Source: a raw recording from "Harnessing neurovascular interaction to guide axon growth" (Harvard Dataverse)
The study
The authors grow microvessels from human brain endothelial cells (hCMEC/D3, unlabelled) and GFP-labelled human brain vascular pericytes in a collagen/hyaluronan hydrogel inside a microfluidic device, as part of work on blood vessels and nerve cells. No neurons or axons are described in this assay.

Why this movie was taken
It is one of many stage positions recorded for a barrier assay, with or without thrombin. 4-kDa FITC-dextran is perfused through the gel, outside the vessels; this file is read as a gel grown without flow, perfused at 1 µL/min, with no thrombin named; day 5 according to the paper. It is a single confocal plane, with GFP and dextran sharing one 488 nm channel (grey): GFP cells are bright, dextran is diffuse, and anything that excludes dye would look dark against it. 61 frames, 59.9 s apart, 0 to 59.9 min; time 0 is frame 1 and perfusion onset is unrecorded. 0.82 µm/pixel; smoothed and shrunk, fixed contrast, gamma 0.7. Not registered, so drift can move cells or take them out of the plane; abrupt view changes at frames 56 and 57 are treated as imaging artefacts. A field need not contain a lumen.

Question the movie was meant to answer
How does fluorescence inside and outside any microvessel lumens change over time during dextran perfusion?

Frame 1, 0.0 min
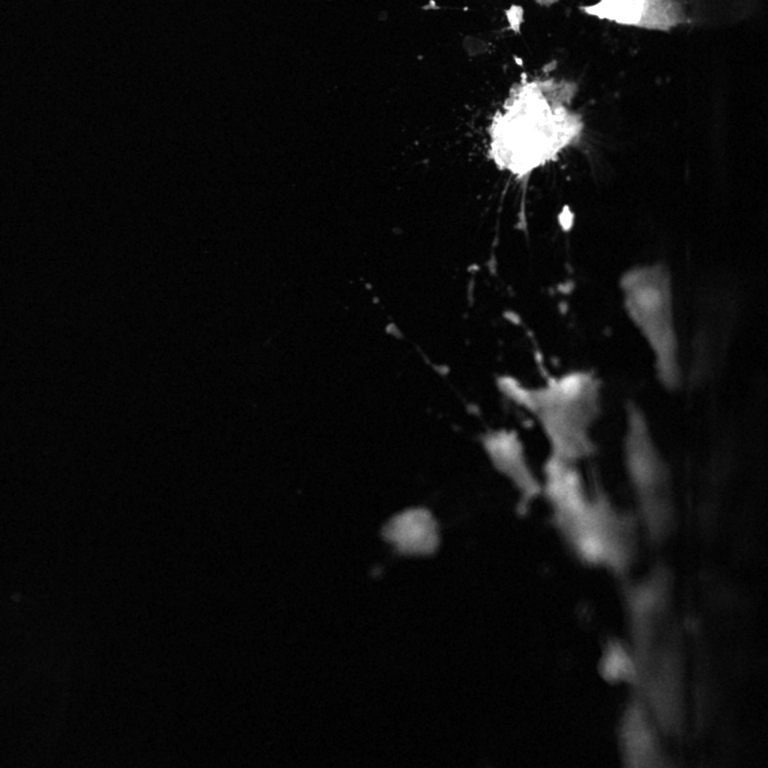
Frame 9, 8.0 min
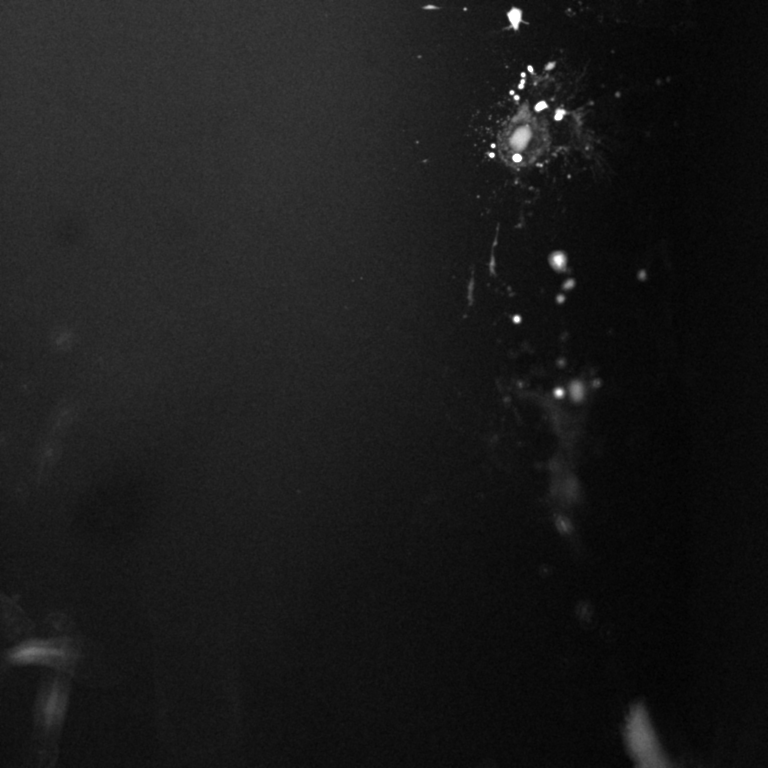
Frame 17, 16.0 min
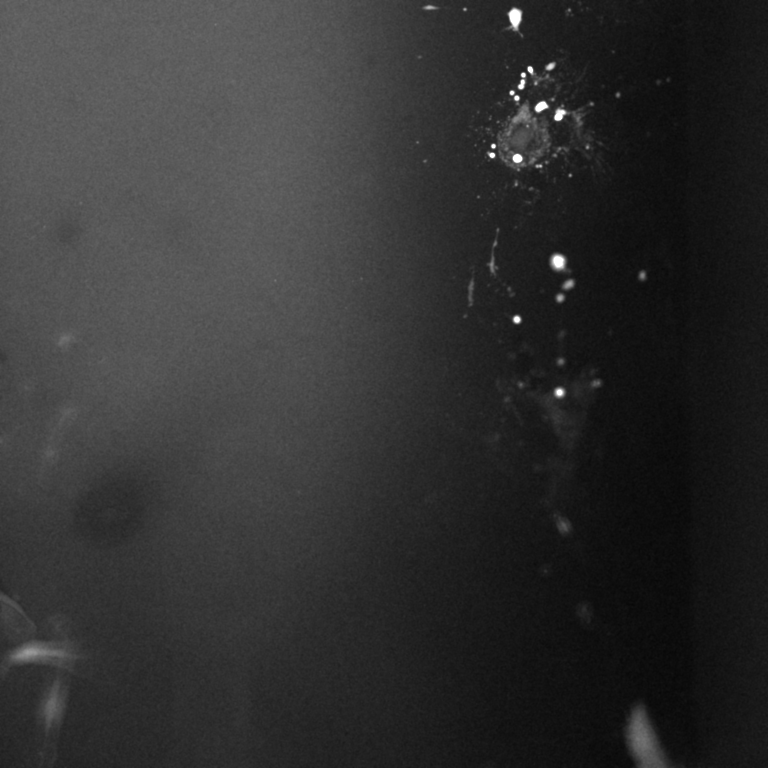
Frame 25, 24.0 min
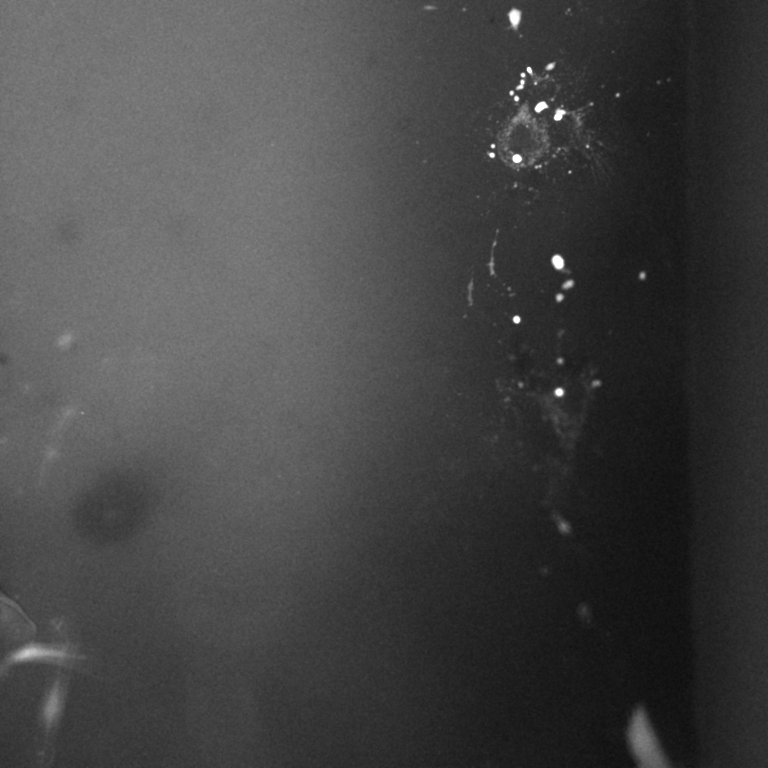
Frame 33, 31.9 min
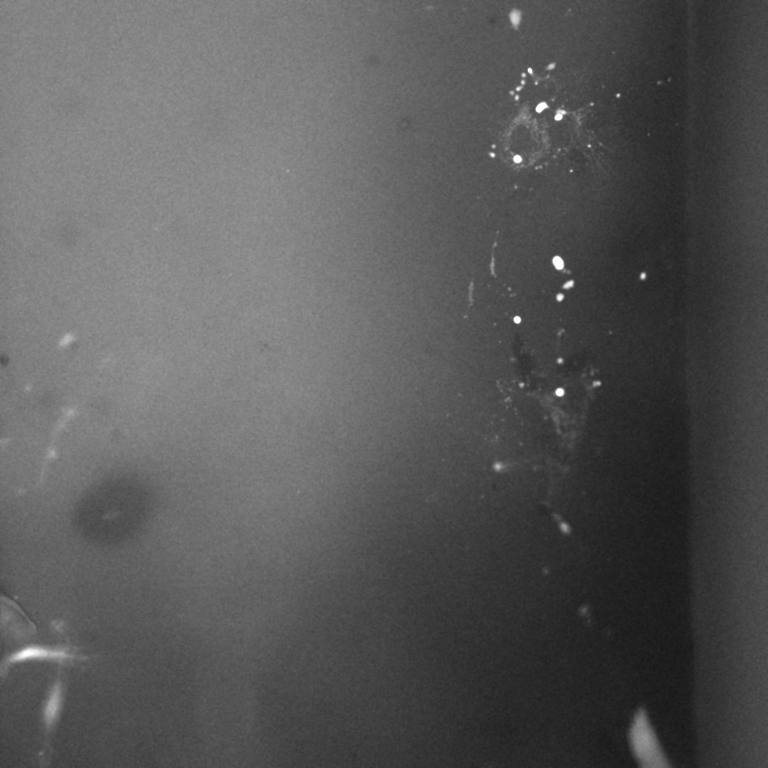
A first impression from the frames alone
Pericyte loss may follow the device layout: most losses lie over the apparent fluid channel, survivors mostly on the gel side. The lost column, the isolated compact cell and the ruptured bright cell all lie between the straight border and the faint line seen after the plane change, in the space where particles appear for single frames. The elongated cells at lower left, on the cell-rich side of that line, keep GFP to 53.9 min. One cell near the border also keeps GFP, so the pattern is not absolute. My inference is that these pericytes had left the gel and spread on a channel surface, where starting perfusion or a passing bubble hit them directly, while gel sheltered the others. The two maps come from different depths and the survivors were out of focus at the start.

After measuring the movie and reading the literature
Glowing support cells vanish as dye perfusion begins
In one field of a blood-vessel-on-a-chip, 8 of 11 glowing objects near a straight wall lost most or all of their glow within about two minutes, just as the optics changed and dye arrived; whether gel sheltered the cells that kept their glow cannot be told, because the gel side could not be seen beforehand.

What could not be tested comes first. This movie has no death dye, no z-stack and no record of flow onset, and none of the five other movies I opened shows wall-side pericytes before dye arrival. Gel shelter, the central claim, therefore cannot be judged.

What is seen is a sudden loss. Eight of eleven GFP objects visible at the start lose most or all of their contrast within two frames from frame 3. Some inner objects are gone by frame 4 and border ones by frame 5. Small fragments stay in place, and the brightest cell becomes a granular ghost. Drift within the plane, bleaching and dye masking do not account for this.

The event is also optical. All six measured fragments sharpen between frames 3 and 4, and mirror-like copies of wall cells and streaks beyond the border disappear by frame 5. Dye then starts to rise, and another field of the same device brightens and shifts at frames 3-6. I infer that fluid began to move, perhaps with a gas-liquid interface, and that wall-side pericytes ruptured or were swept off. The sharpening could equally mark a focal change, the mirror scores are modest, and no bubble is resolved, so I put this at about 0.55.

The spatial rule is weaker. All eight abrupt losses do lie right of the later faint line, and the lower-left survivors lie left of it. Of 89 transient particles in frames 47-55, 87 lie at x=288 or beyond, which fits fluid to the right. Against it: two lie further left, 22 lie at or beyond x=672, many past the supposed wall; nine of 55 earlier detections lie far left; dye is slowest beside the border; one border cell survives; and the overlay joins two depths whose alignment I could confirm only by eye. Most important, almost nothing on the left was detectable before the event. Cells lost there could not have been counted.

In the same-device field that looks like gel interior, four of six objects keep at least 0.66 of their contrast, one fades slowly and one is ambiguous. That is another field at unknown depth, so it is no matched control.

The paper passages I read do not report this loss. Bubble damage to adherent channel cells is known (PMC6632054), as is sudden loss of cytosolic dye under fluid force (PMC7836507). What is left as new is one apparent instance in GFP pericytes, not a demonstrated protective effect of gel.

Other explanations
1. Selection by optics: gel-side cells were invisible beforehand, so only survivors could be counted there. The invisibility is shown. It could produce the spatial rule with no shelter; about 0.5 that it explains most of the rule (a separate question from the cause of loss).
2. Focus or refractive change with little true loss: about 0.25. For: all six puncta sharpen at frame 4, out-of-focus rings appear, slow focal drift continues. Against: fragments in the same column remain detectable at the same x,y while bodies vanish, a granular ghost stays at the cell's site, and loss never reverses through frame 55.
3. Bodily detachment without rupture: not separable from rupture for the objects that leave no ghost; included in the best explanation.
4. Bleaching: about 0.02; objects are steady for three frames, then drop together.
5. Dye masking: about 0.02 here, since dextran is near zero. It is a real concern for slow fading elsewhere, e.g. field04 555,563 going from +19 to negative as dye rises.
6. Dark silhouettes are the lost pericytes: not supported. Dark pixels cover 0.4% of the frame-1 GFP mask and 8.7% outside it in the same box.
Data handling: single plane, all 61 frames used, no projection or averaging over time. Smoothing, shrinking, clipping and gamma cannot create an 8-object drop; clipping makes the brightest drops lower bounds. The layout overlay does combine two depths, and could misplace the line.

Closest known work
Nearest opened: PMC6632054 (passages). Bubbles in microfluidic channels damage adherent cells through moving air-liquid interfaces; HUVECs, calcein. Same: likely cause, adherent cells in a channel. Differs: deliberate bubbles, endothelium, no gel comparison. Left as new: only an apparent instance in GFP pericytes in one gel-device field; the gel-versus-channel contrast is unproven.
PMC7836507 (opened, passages): fluid force ruptures still-attached NBT-II cells, which lose calcein. Same: sudden loss of cytosolic label. Differs: flasks, no gel.
PMC3473031 (not opened, abstract): air bubble contact alters endothelial calcium and mitochondrial potential. Differs: no loss map.
PMC10378615 (not opened, abstract): perfused hydrogel-embedded cultures; no shelter test in the abstract.
Seven searches found no paper mapping pericyte loss to gel versus channel; this is not proof of absence.

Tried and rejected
A check returned no output; rerun with a faster background filter as a check. Template matching of silhouettes across the view change was barely above null. Particle counts in frames 3-4 are contaminated by the loss itself and were not used; 31 of 55 detections in frames 6-46 fall in x 480-576, many near a fixed process, so those early counts are a weak guide. Fluctuations in highHA movies come with moving particles and line jitter and were not scored as loss. Early dips in field04 coincide with cells shifting out of fixed masks and mostly recover by frame 8. The mirror-symmetry optimum in frames 5-7 sits at the search edge (r=0.37-0.40), so it shows no mirror there, but also shows that r of this size arises without one; frame 2 (r=0.28) is below it.

